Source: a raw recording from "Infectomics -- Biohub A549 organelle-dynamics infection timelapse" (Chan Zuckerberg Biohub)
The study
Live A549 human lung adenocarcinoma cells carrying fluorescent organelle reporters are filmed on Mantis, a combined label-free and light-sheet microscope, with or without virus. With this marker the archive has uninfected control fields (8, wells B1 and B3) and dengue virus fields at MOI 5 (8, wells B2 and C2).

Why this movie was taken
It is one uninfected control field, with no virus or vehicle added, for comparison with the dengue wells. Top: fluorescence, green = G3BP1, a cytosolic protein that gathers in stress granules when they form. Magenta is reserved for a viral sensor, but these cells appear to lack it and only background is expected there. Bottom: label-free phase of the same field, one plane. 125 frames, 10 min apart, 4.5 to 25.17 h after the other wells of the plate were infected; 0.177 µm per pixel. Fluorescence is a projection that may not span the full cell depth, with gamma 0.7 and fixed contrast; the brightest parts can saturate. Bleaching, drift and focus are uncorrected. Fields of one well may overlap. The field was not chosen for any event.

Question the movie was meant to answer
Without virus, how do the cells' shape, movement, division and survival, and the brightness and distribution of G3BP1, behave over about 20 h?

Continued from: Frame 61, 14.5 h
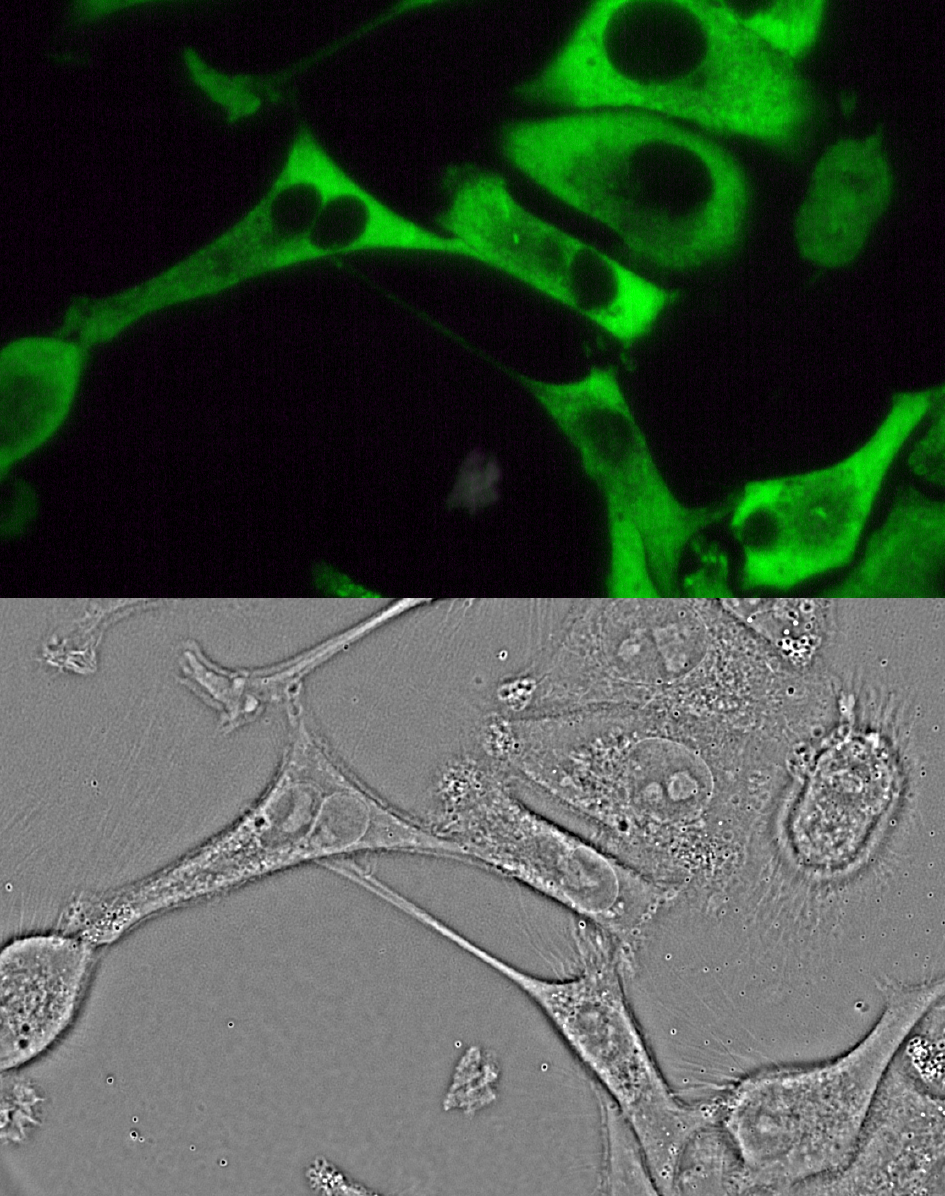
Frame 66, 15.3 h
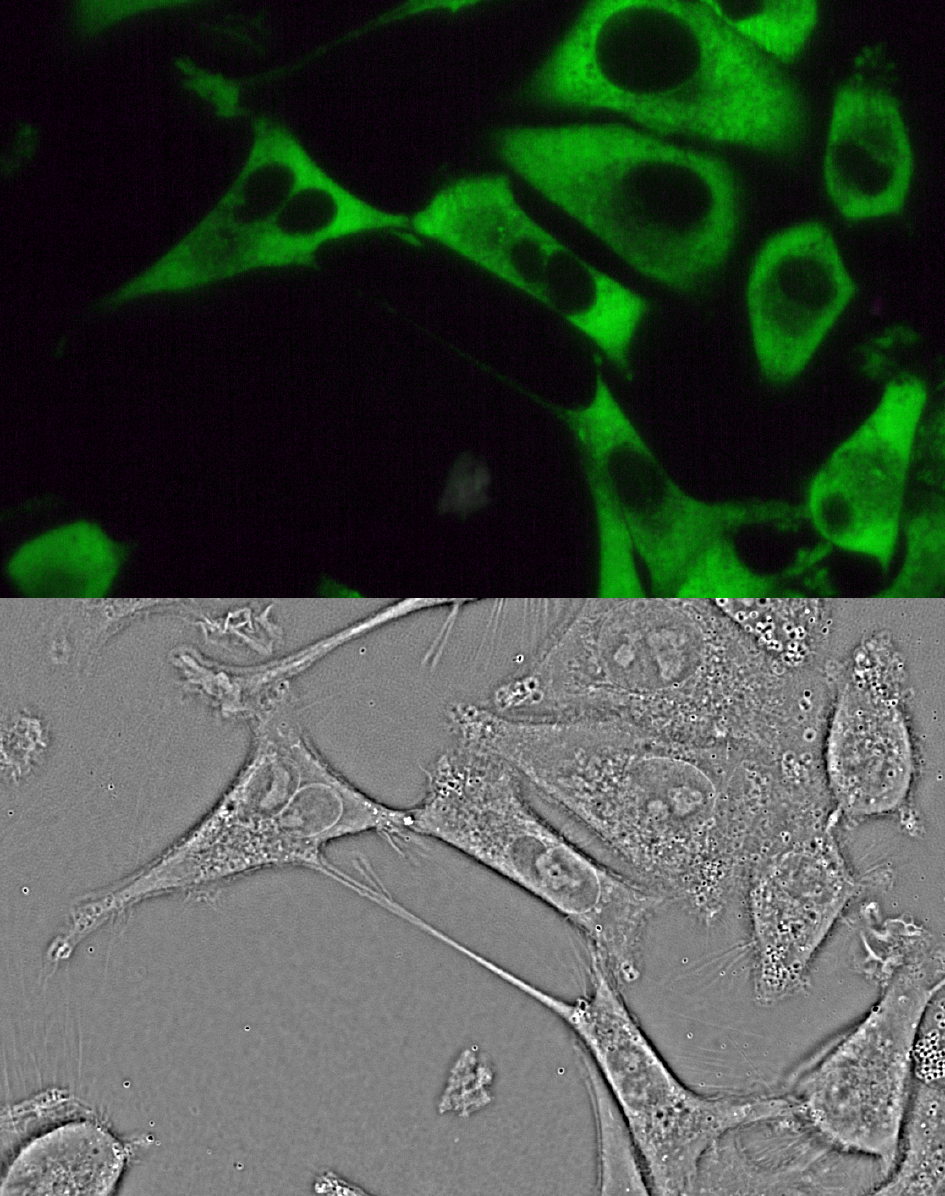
The oval neighbour completes division, making the earlier mitotic reading secure. By 14.7 h, about 30 min after rounding, a waist separates two daughters covered in rounded blebs. In other cells, such blebs vent actomyosin-generated pressure during cytokinesis, so they need not signal death; here they have largely subsided by 14.8 h. A thin link with a dense phase spot, probably an intercellular bridge and midbody, still joins the daughters at 15.3 h, so abscission is unproven. Each daughter already holds a compact G3BP1-poor gap at 14.7 h, probably its condensed chromosomes. These gaps enlarge as the cells spread, consistent with nuclear envelope sealing, import and chromatin decondensation.

The first compact cell loses the large flat neighbour's daughter between 14.7 and 14.8 h, so that contact did not last. Its junction with its presumed sister narrows to a point, while the sister's two compartments separate again.

The bright cell tapers toward the earlier daughter, then releases that tip by 15.3 h as a ruffle grows at its opposite end. Its foci fade, further evidence against developing stress granules.

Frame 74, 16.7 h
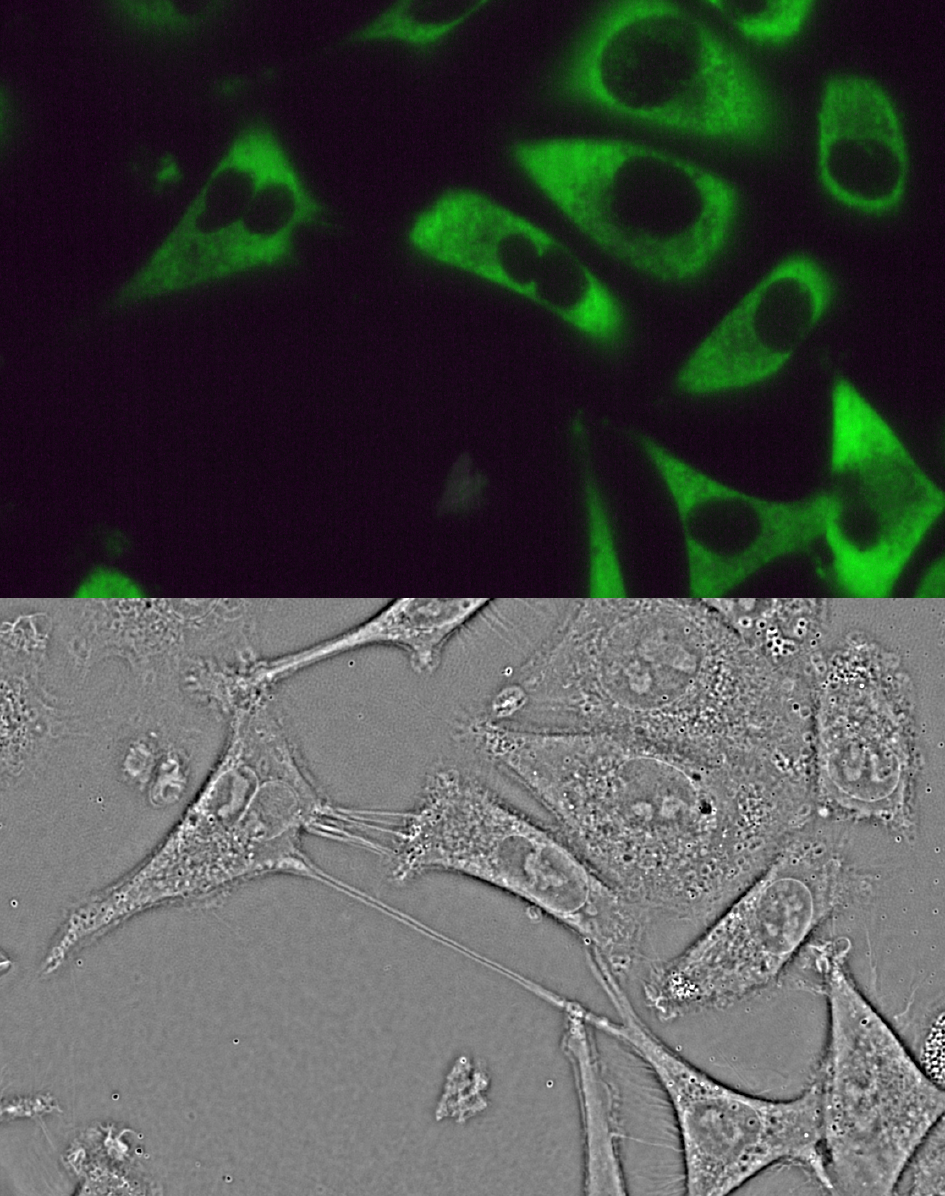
The oval cell's daughters complete their return to interphase and separate as migrants. The upper flattens beside the cluster, while the lower sends a front about 19 µm away from its sister with its nucleus at the rear. Both now have large, sharply G3BP1-free nuclei with phase-visible nucleoli, consistent with renewed import and nucleolar reassembly. Their link is no longer clear at 16.7 h, but abscission remains unproven.

The bright cell stretches until 16.0 h, then withdraws its upper tip about 17 µm by 16.2 h, probably through adhesion release and contraction. Nuclear exclusion blurs as it compacts and returns as it re-spreads, again favouring thickening over mitosis.

The presumed compact sisters part after 15.8 h, leaving a gap spanned by parallel, probable retraction fibres. The second's compartments remain notched, so lobed versus double nuclei stays open.

A margin cell shows many discrete G3BP1 specks at 15.8 h, the most granule-like pattern so far; a brief condensate in that one cell is possible, but no field-wide stress-granule response follows. The viral-channel rise at 16.7 h also covers empty substrate, so it is background.

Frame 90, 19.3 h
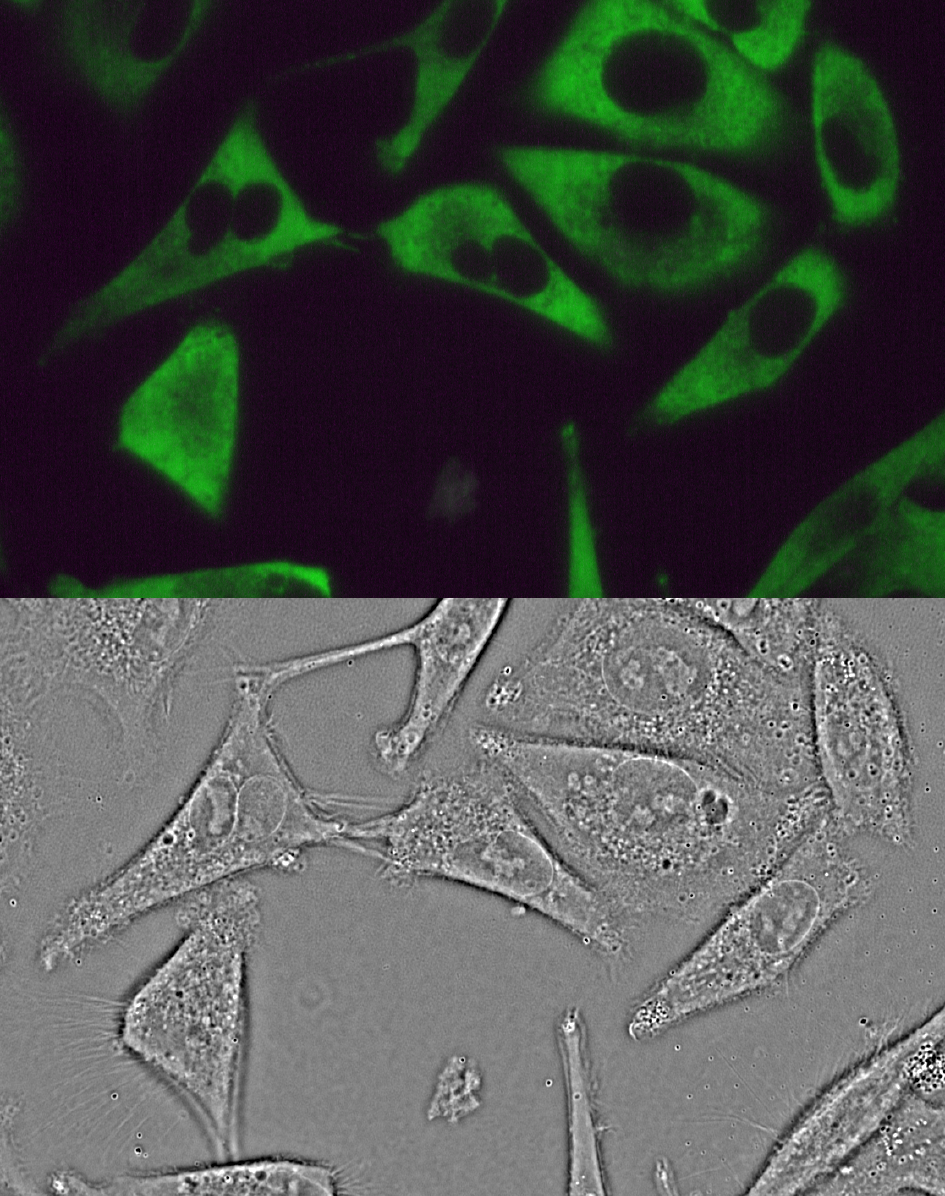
Migration dominates this interval, with no division visible, and tethers between cells are made and broken. The earlier daughter and bright cell part by 17.5 h. The daughter loses its leftward arm by 18.0 h, becomes compact, then re-elongates toward the margin. A long, phase-visible strand from the first compact cell toward it thins and is gone by 18.8 h, probably through adhesion release.

A cell entering from below reorients its ruffled lamella toward the first compact cell and meets it by 19.3 h, trailing a tail and retraction fibres. Nuclear exclusion of G3BP1 is lost from view as it compacts, but its persistent ruffle favours thickening over mitotic entry.

The compact sisters extend tips that nearly close their gap, so their separation is again reversing. Beside one cluster nucleus, a dense spot becomes a roughly 5 µm rounded body, perhaps a vacuole or engulfed debris.

G3BP1 dims sharply across the field at 16.8 h for one frame, and looks brighter and crisper at 18.0 h; both are probably focus changes rather than protein turnover, and no stress-granule response appears.

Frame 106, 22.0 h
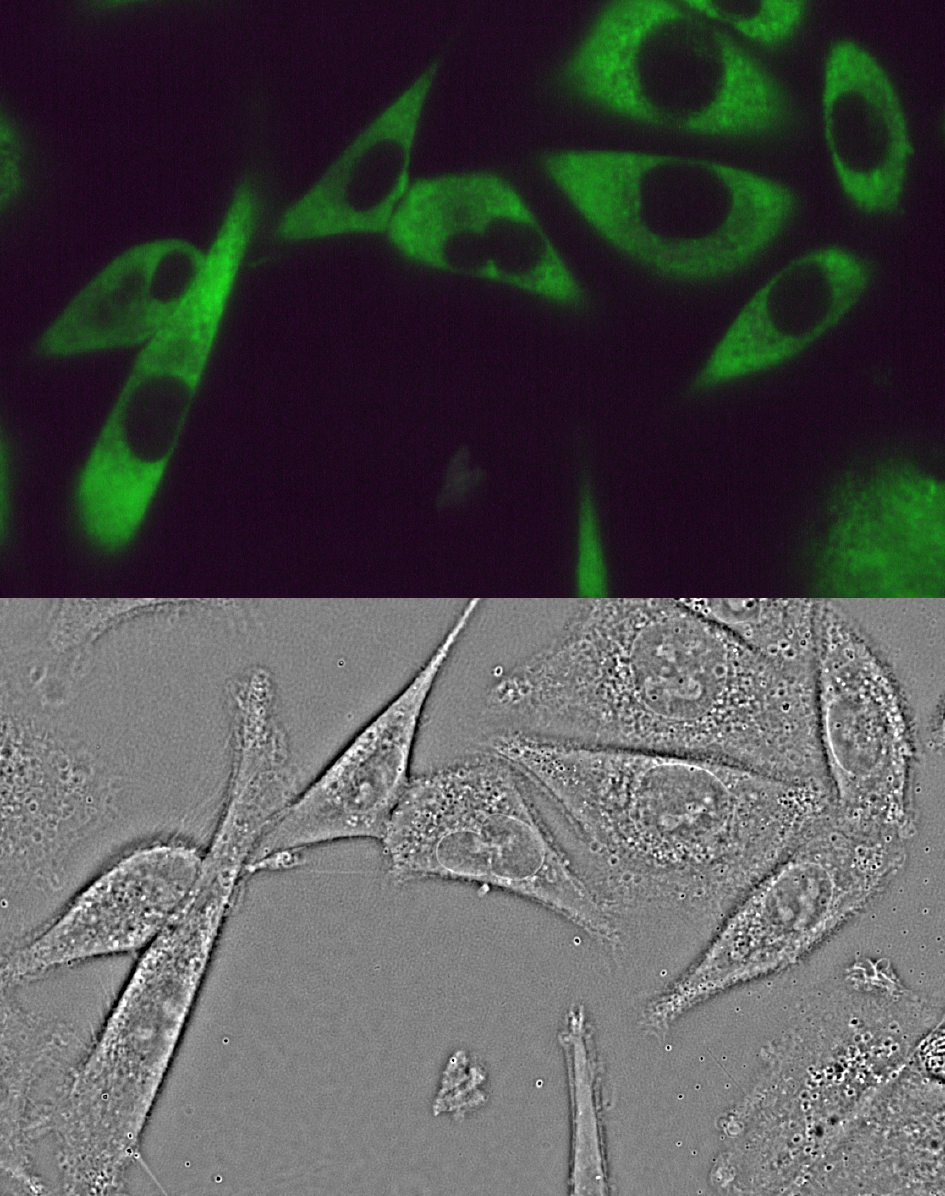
The cell that came from below resolves the 19.3 h ambiguity: it stays in interphase. It contacts the first compact cell by 19.7 h, still thick. As it flattens, its G3BP1-free nucleus reappears at 20.7 h, and it stretches along its neighbour to about 68 µm. A broad lamella spreads from its opposite end from 20.7 h while its contacting end also advances, so protrusion at both ends probably drives the stretching. The first compact cell withdraws its upper tip and shortens by 22.0 h.

The presumed compact sisters touch briefly around 20.2 h, then part as the upper cell, probably the upper earlier daughter, freed of its long arm by 19.7 h, migrates into their gap. Its nucleus advances roughly 33 µm, a taut tail trails behind, and it builds a close border with the second compact cell. That cell's nuclear outline now looks continuous but notched in phase, favouring a lobed nucleus.

The rounded body beside the cluster nucleus is no longer evident. No division occurs in view, and G3BP1 remains diffuse without evident stress granules.

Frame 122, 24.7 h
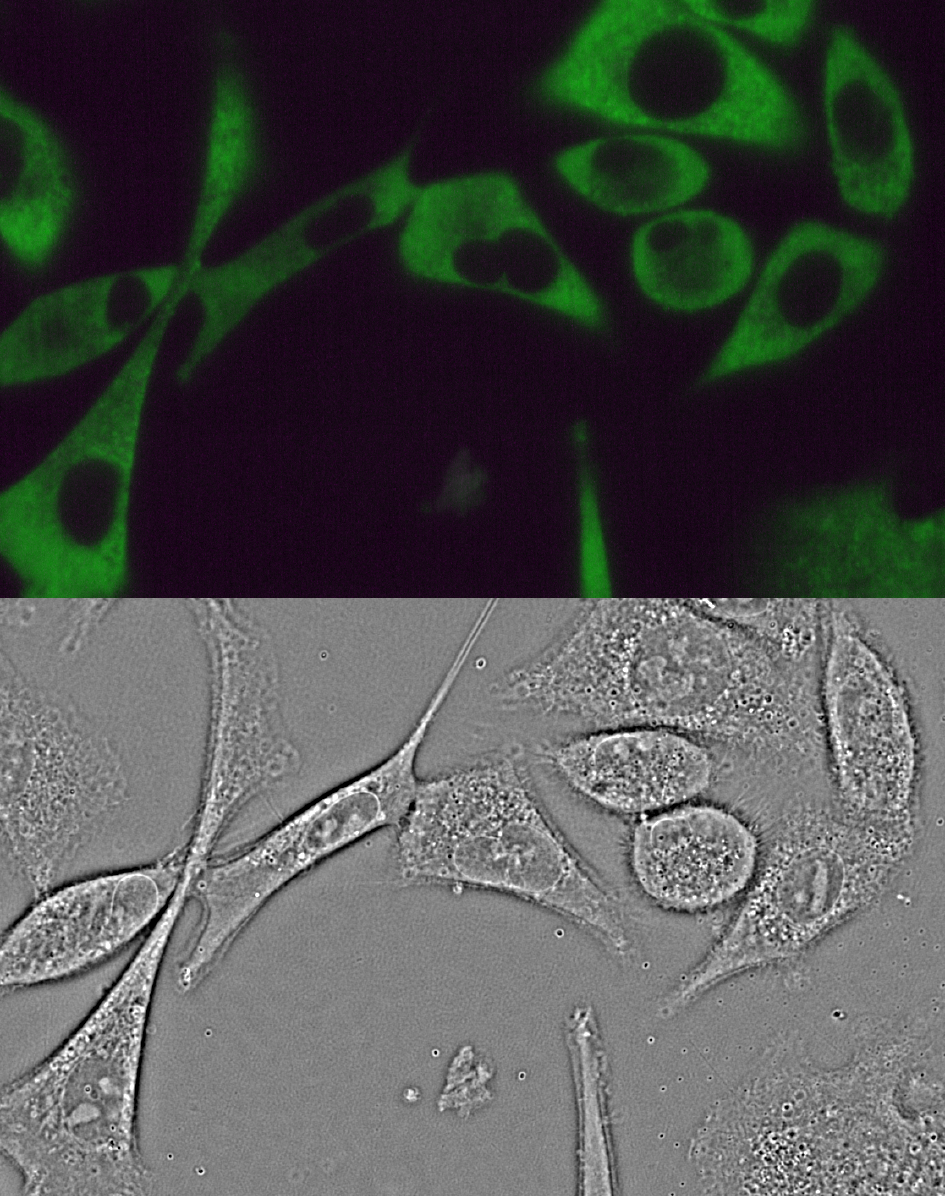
The lower cluster cell enters mitosis, so even a cell flanked by close neighbours still divides after about 18 h of filming. It is spread, with a G3BP1-free nucleus, at 22.5 h; by 22.7 h that exclusion is lost, probably through nuclear envelope breakdown, as it draws in to a 33 µm oval. At 23.0 h it is a 22 µm sphere crossed by a short G3BP1-poor line, probably the metaphase plate. It elongates across that line at 23.3 h, cleaves amid large blebs at 23.5 h, and two daughters are present by 23.7 h. Both then regain G3BP1-poor compartments, suggesting resealed envelopes and import. The upper re-spreads into a spindle, while the lower stays round with an eccentric, indented nucleus. They still touch, so abscission is unproven.

The cell that came from below is stretched between opposing lamellae. Its nucleus follows the lower one by about 18 µm, while its middle thins to a neck, probably a mix of traction and squeezing by neighbours. The upper cell that moved into the sisters' gap extends a process to that neck, its nucleus elongating along the axis. The first compact cell's edge beads with small blebs from 22.5 to 23.2 h, but it keeps a G3BP1-free nucleus and smooths again.

G3BP1 specks in the stretched cell's upper tip last from about 22.5 to 23.3 h and then fade; no stress-granule response appears.

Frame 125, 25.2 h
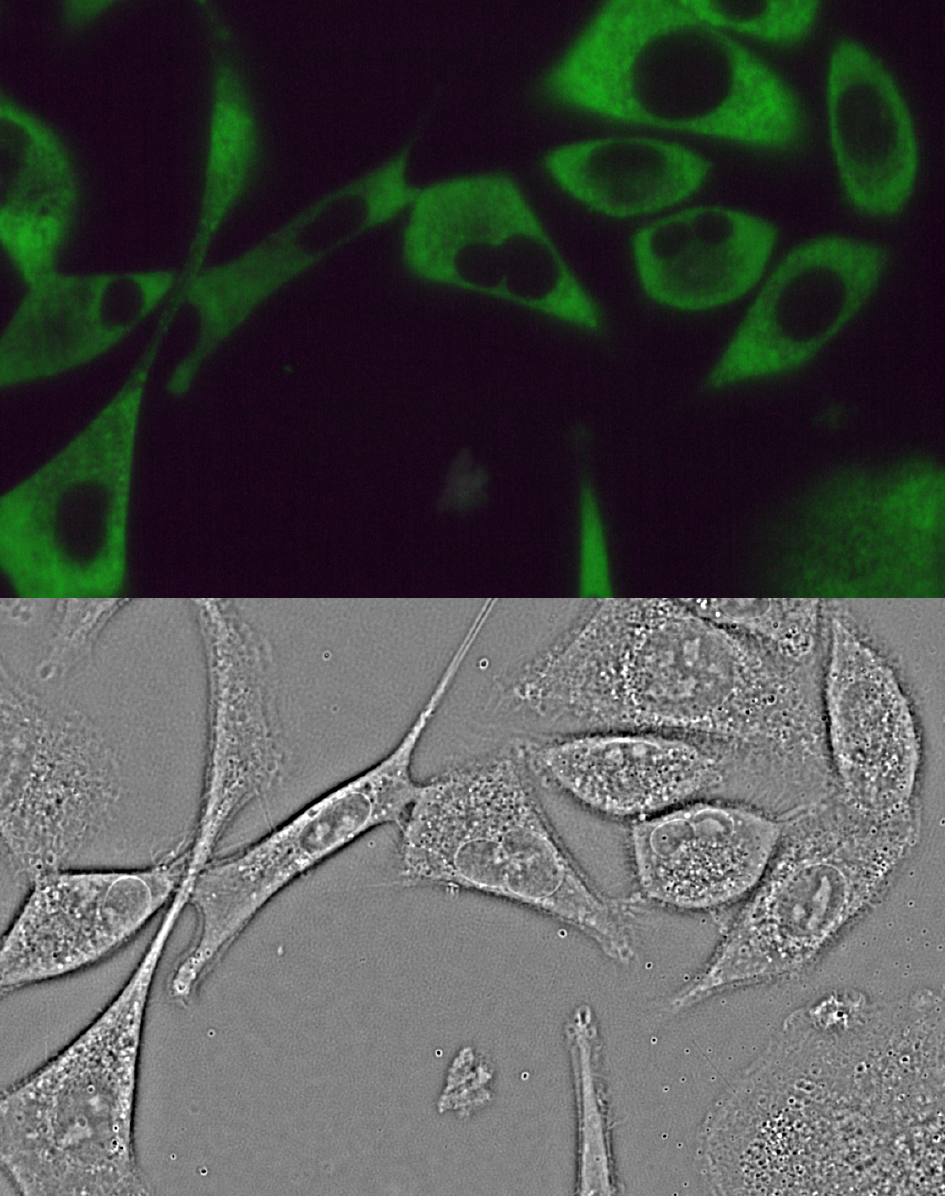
The lower daughter of the cluster division now leaves its rounded state, completing the visible return to interphase about 1.5 h after the daughters first appeared. It remains round until about 24.8 h, then lengthens from roughly 23 to 26 µm and gains corners facing its neighbours, probably as adhesions re-form and cortical tension falls. Its nucleus resolves into two G3BP1-free lobes with a septum between them, and phase shows nucleolus-like bodies. Uneven chromosome gathering at mitotic exit could produce this, so the second compact cell's notched nucleus may have a similar origin; lobed versus double nuclei remains open in both.

The stretched cell's neck thins and holds less G3BP1, consistent with continued stretching, but it does not break. The large margin cell fills its edge notch and builds a ruffle.

Thus the uninfected baseline is continual migration, four divisions in view, no evident death, and mostly diffuse G3BP1 without a field-wide stress-granule response. G3BP1 signal has fallen to about half its starting level; bleaching is likely, so this need not mean less protein.

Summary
Uninfected A549 cells here live by two linked programs. Between divisions they crawl: actin-driven lamellae pull on adhesions, nuclei follow, and tails stretch until they release, as at 7.2–7.3 h and 9.3 h. Contacts form, hold tension, break and sometimes re-form, as between the compact pair. At mitosis, cells round up and lose nuclear exclusion of G3BP1, probably through nuclear envelope breakdown. A G3BP1-poor line, probably the metaphase plate, is visible in three of them. They then cleave, sometimes amid blebs that subside within about 10 min, regain G3BP1-poor nuclei and re-spread.

Four divisions are visible, with cleavage first evident at about 11.0, 13.0, 14.7 and 23.5 h. Three took roughly 30 min from loss of nuclear exclusion to cleavage; the last took about 50 min, with two separate daughters by 23.7 h. Several compactions that blurred nuclear exclusion (7.7, 16.2 and 19.3 h) ended in re-spreading, so loss of exclusion alone does not prove mitosis. From 16.7 to 22.0 h migration dominated. G3BP1 stayed mostly cytosolic throughout, consistent with no broad translation arrest, although translation was not measured.

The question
Largely answered for this field. Shape change, migration and division are clear: the frames at 9.2, 13.2, 15.3 and 25.2 h show tails, rounded daughters, a linked daughter pair and re-spread cells. No death was evident, but cells that left the field cannot be followed, and in another field of the same well one uninfected cell breaks up by 19.8 h, so the baseline death rate is not zero.

G3BP1 distribution is also fairly clear: diffuse and cytoplasmic, with only local specks and no field-wide stress-granule response. In a dengue field filmed the same way, some cells carry many bright round G3BP1 foci by 16 h and again late. Counted alike, compact specks average about 9 per 1000 µm² of cell area here but exceed 30 there after 22 h, although ruffles and dying cells add to such counts. Granules that obvious would not have been missed here, but very small ones could be.

Brightness falls. Mean G3BP1 signal ends at about half its starting level, and the other fields checked, two control and one dengue, end at 0.48–0.61 of theirs, with many of the same frame-to-frame jumps, including a one-frame dip at 16.8 h. Bleaching and focus or illumination are therefore likelier than a change in the protein, though none of them was measured directly. One field cannot give the variation between wells.

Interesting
1. Abnormal nuclei may arise at mitotic exit. The first compact cell appears binucleate until about 21.7 h, the second has lobed or double nuclei, and the lower daughter of the last division is bilobed at 25.2 h after staying round longer than its sister. Chromosome missegregation or uneven envelope reassembly could explain that daughter. The shapes are fairly secure, the cause speculative. Test with H2B and lamin reporters and lineage tracking.

2. Small G3BP1 foci persisted for hours, from about 5 to 15 h, beside the second compact cell's nuclei without stress. They could be small RNA condensates, reporter aggregates, material near the centrosome or cytoplasm in a nuclear fold. Confidence is low. Test with poly(A) RNA, eIF4G and centrosome staining, cycloheximide, and arsenite as positive control, which brings granules within about 6 min in other cells [PMC10824102].

3. Contacts have different outcomes: some are followed by repolarization away, others persist or re-form. In neural crest, cells retaining E-cadherin tend to stay together, while switching to N-cadherin brings contact inhibition [PMC4552721]; a similar balance may act here, with moderate confidence in the behaviour and low in the mechanism. Test by scoring many collisions against isolated cells, with Rac and E-cadherin perturbation.

